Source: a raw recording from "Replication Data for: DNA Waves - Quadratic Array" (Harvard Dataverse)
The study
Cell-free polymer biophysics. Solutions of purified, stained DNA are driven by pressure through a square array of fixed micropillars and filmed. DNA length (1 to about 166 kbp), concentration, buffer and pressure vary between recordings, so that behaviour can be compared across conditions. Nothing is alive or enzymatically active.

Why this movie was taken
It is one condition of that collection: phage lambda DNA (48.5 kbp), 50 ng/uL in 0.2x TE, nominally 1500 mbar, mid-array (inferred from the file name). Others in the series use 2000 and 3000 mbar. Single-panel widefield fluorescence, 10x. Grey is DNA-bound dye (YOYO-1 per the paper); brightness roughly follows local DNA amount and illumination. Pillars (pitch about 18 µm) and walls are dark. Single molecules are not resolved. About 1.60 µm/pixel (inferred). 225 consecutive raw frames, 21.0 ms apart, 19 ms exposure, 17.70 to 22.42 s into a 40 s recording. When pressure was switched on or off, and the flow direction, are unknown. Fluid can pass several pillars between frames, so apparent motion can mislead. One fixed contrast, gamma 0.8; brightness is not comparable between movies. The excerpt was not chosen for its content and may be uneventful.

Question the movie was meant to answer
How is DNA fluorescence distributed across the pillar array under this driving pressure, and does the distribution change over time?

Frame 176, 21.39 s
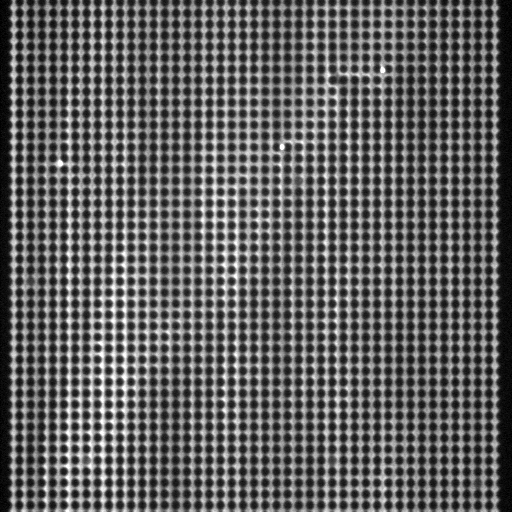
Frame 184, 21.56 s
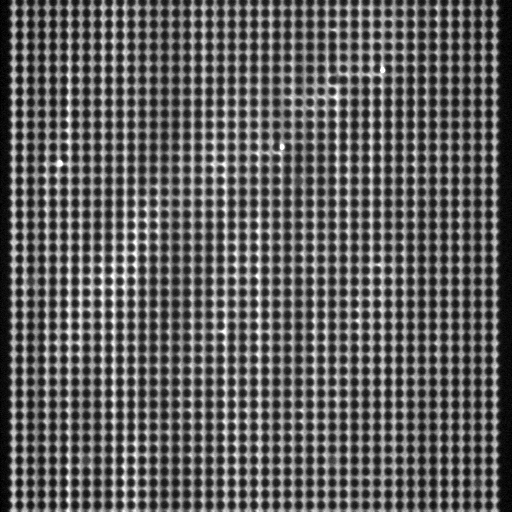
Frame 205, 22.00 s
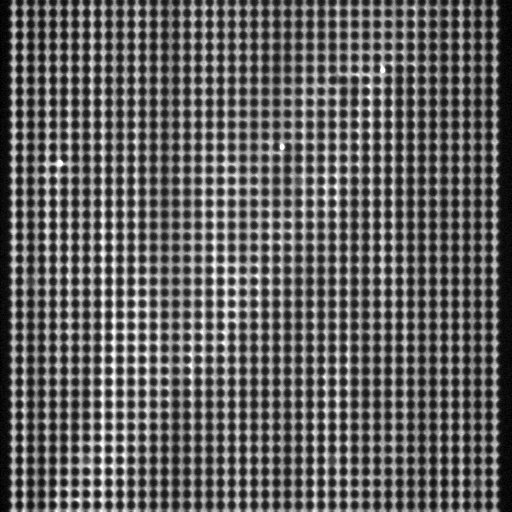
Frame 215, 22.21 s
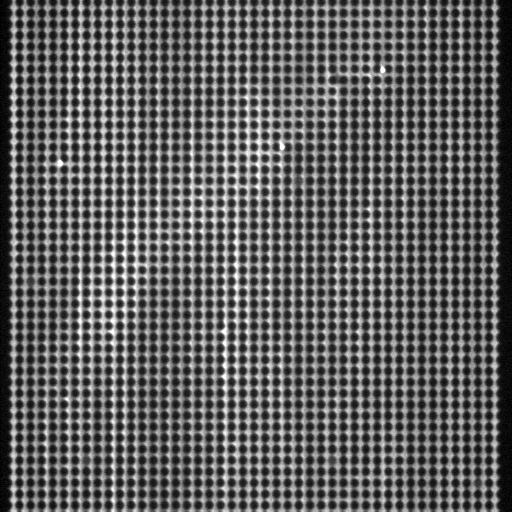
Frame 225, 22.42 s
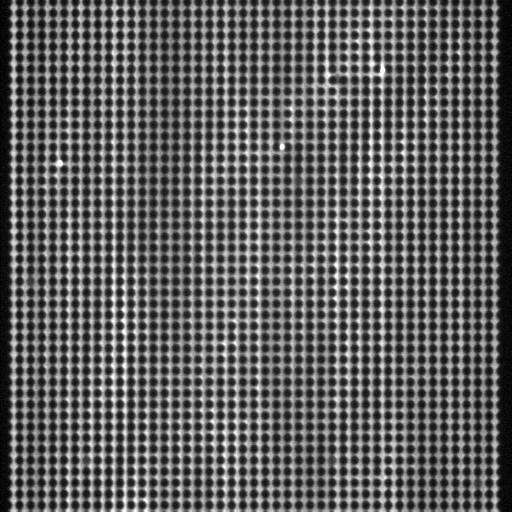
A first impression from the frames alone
A lasting transverse DNA-rich thread forms between two obstacles and outlives the waves. Seen: the object appears at about 21.20 s. From about 21.30 s the cross-gaps along one row between it and the dark site are bright, and they remain so to 22.42 s, weakening and recovering as waves pass. Every other cross-gap brightening seen lasts only tenths of a second. Inference: either two blocked gaps create a lasting sideways stream, or DNA is physically strung between posts as a fibre. The second option would be flow-induced bridging, not a flow pattern, and the notes do not consider it.

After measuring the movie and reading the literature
Clogged gap switches on a sideways DNA band
When one DNA clump plugged a gap between pillars, the row between it and an older plugged gap stayed filled with DNA instead of filling mainly when waves passed, and the row went back to filling with the waves once the clump left, which fits diverted flow rather than a fibre.

What cannot be tested comes first. No velocities, flow direction or pressure-off frames are available, and there is one pair of plugs, with one arrival and one departure. The brightness change is seen; sideways flow as its cause is inferred.

At frame 167 a bright clump, presumably DNA, lodges in one gap. Three to four frames later the row leading to an older dark plug brightens and stays bright: its median rises from 110 to 141, and its excess over neighbouring rows stays above 15 in 54 of 54 frames. The first reader's lasting link is therefore real. But the row was already brighter than its neighbours, in 80% of earlier frames by the same measure, and lasting bright gaps also flank the dark plug.

Is it a fibre or a stream? The brightening fades away from the clump, the row above dims, and a second arm appears on the far side, where nothing could hold a fibre. At 2000 mbar the plug is still there and the row is bright in 225 of 225 frames. At 3000 mbar it is bright in 136 of 136 frames until the clump leaves; the row then drops from 154 to 90 in four frames and fills again only with waves. The partnerless arm disappears too, while the dark plug remains. A fibre carried away with the clump could match the timing, but not the surrounding pattern.

Some measurements limit the claim. Three of four plugs show the same-signed four-lobed pattern; the one near the wall does not. Two places without a visible plug score nearly as high, so the pattern is not a fingerprint of plugging. On departure the loss is mainly in the two or three columns nearest the clump, while the column next to the dark plug does not change. Against short-term wave fluctuation the departure step ranks fifth of 1,620. DNA held in vortices without through-flow is not excluded.

If flow is upward on the image, as wave travel and the clump's tail suggest, the shared row would lie just before one plug and just after the other, so fluid leaving one lane could refill the other. That is inference. Only the row between the plugs was continuously bright, against 54-81% of frames for partnerless arms, but adding two separate arms could also explain this.

Flow diverted by a clog is ordinary. The nearest paper opened, PMC10893274, describes persistent local flow states in disordered arrays and no local bias in square ones. What remains as new is a single case of a natural plug reversibly imposing such a bias in a square array. The source paper could not be read, so absence from it is not established.

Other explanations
1. DNA fibre strung between the plugs (about 6%). For: lasting and narrow; a fibre carried off with the clump could vanish as fast. Against: partnerless right arm, darkened row above, rise fading from the object, no strand left on the dark plug, normal wave filling afterwards. Width (2.6-3.5 px against 3.2-3.4 px for ordinary cross-gaps) does not discriminate.
2. DNA shed from the clump, held temporarily in the cross-gap vortices without through-flow (about 9%). For: 3-4 frame delay; published accumulation and shedding in such vortices. Against: row above darkens; far-side arm responds too. Brightness alone cannot exclude it.
3. Passing waves only (about 2%). Against: 54 of 54, 225 of 225 and 136 of 136 frames.
4. Glare, drift, splice or display artefact (about 3%). Glare would not darken neighbours, and the row is equally bright at 2000 mbar with a much dimmer object. Frame differences are even, 8.0-9.2; field mean 84.0-85.1.

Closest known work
- PMC10893274 (opened, parts): nearest. Same: quadratic DNA-wave array; cross-gap stagnation zones accumulate and shed DNA; local pillar arrangement sets persistent flow states and preferred paths in disordered arrays. Differs: fixed designed disorder, and its quadratic array averages out with no local bias. Left as new: one natural plug in a square array producing, then losing, a local bias.
- PMC10603618 (opened, keyword passages): pillar symmetry shapes the waves; nothing on plugs in the passages returned.
- PMC10203338 (opened, passages): polymer clogging and unclogging with conductivity decline in a micromodel; no waves, and no lateral link in the passages read.
- PMC6102238 (not opened, abstract): cross-talk between clogged pores through particle redistribution.
- PMC4538384 (not opened, abstract): sub-second streamers from flocs on micropillars; nearest to the fibre reading.

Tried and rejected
- Wave-reference slope as a stream/fibre test: correlations 0.33 and 0.31, not decisive.
- Width as a stream/fibre test: same as ordinary cross-gaps.
- Flow direction from cross-correlation: waves travel upward on the image, but this is not fluid velocity.
- Four-lobe index as a plug detector: rejected; high at two unplugged places and negative at one plug.
- Comparison of the plug at (282,146) present and absent: row excess 18 and 24 against 6, but across different pressures.
- Synchronous column-by-column loss in the 3000 mbar movie: not demonstrated.
- The rest of each recording, including pressure-off, was not available.
- Processing: averaging did not create the result, since it is visible in single frames and in frame-by-frame traces. Depth projection by the widefield microscope could hide whether the band fills the channel depth. The excerpt limits its known duration: start and end were seen in different movies.

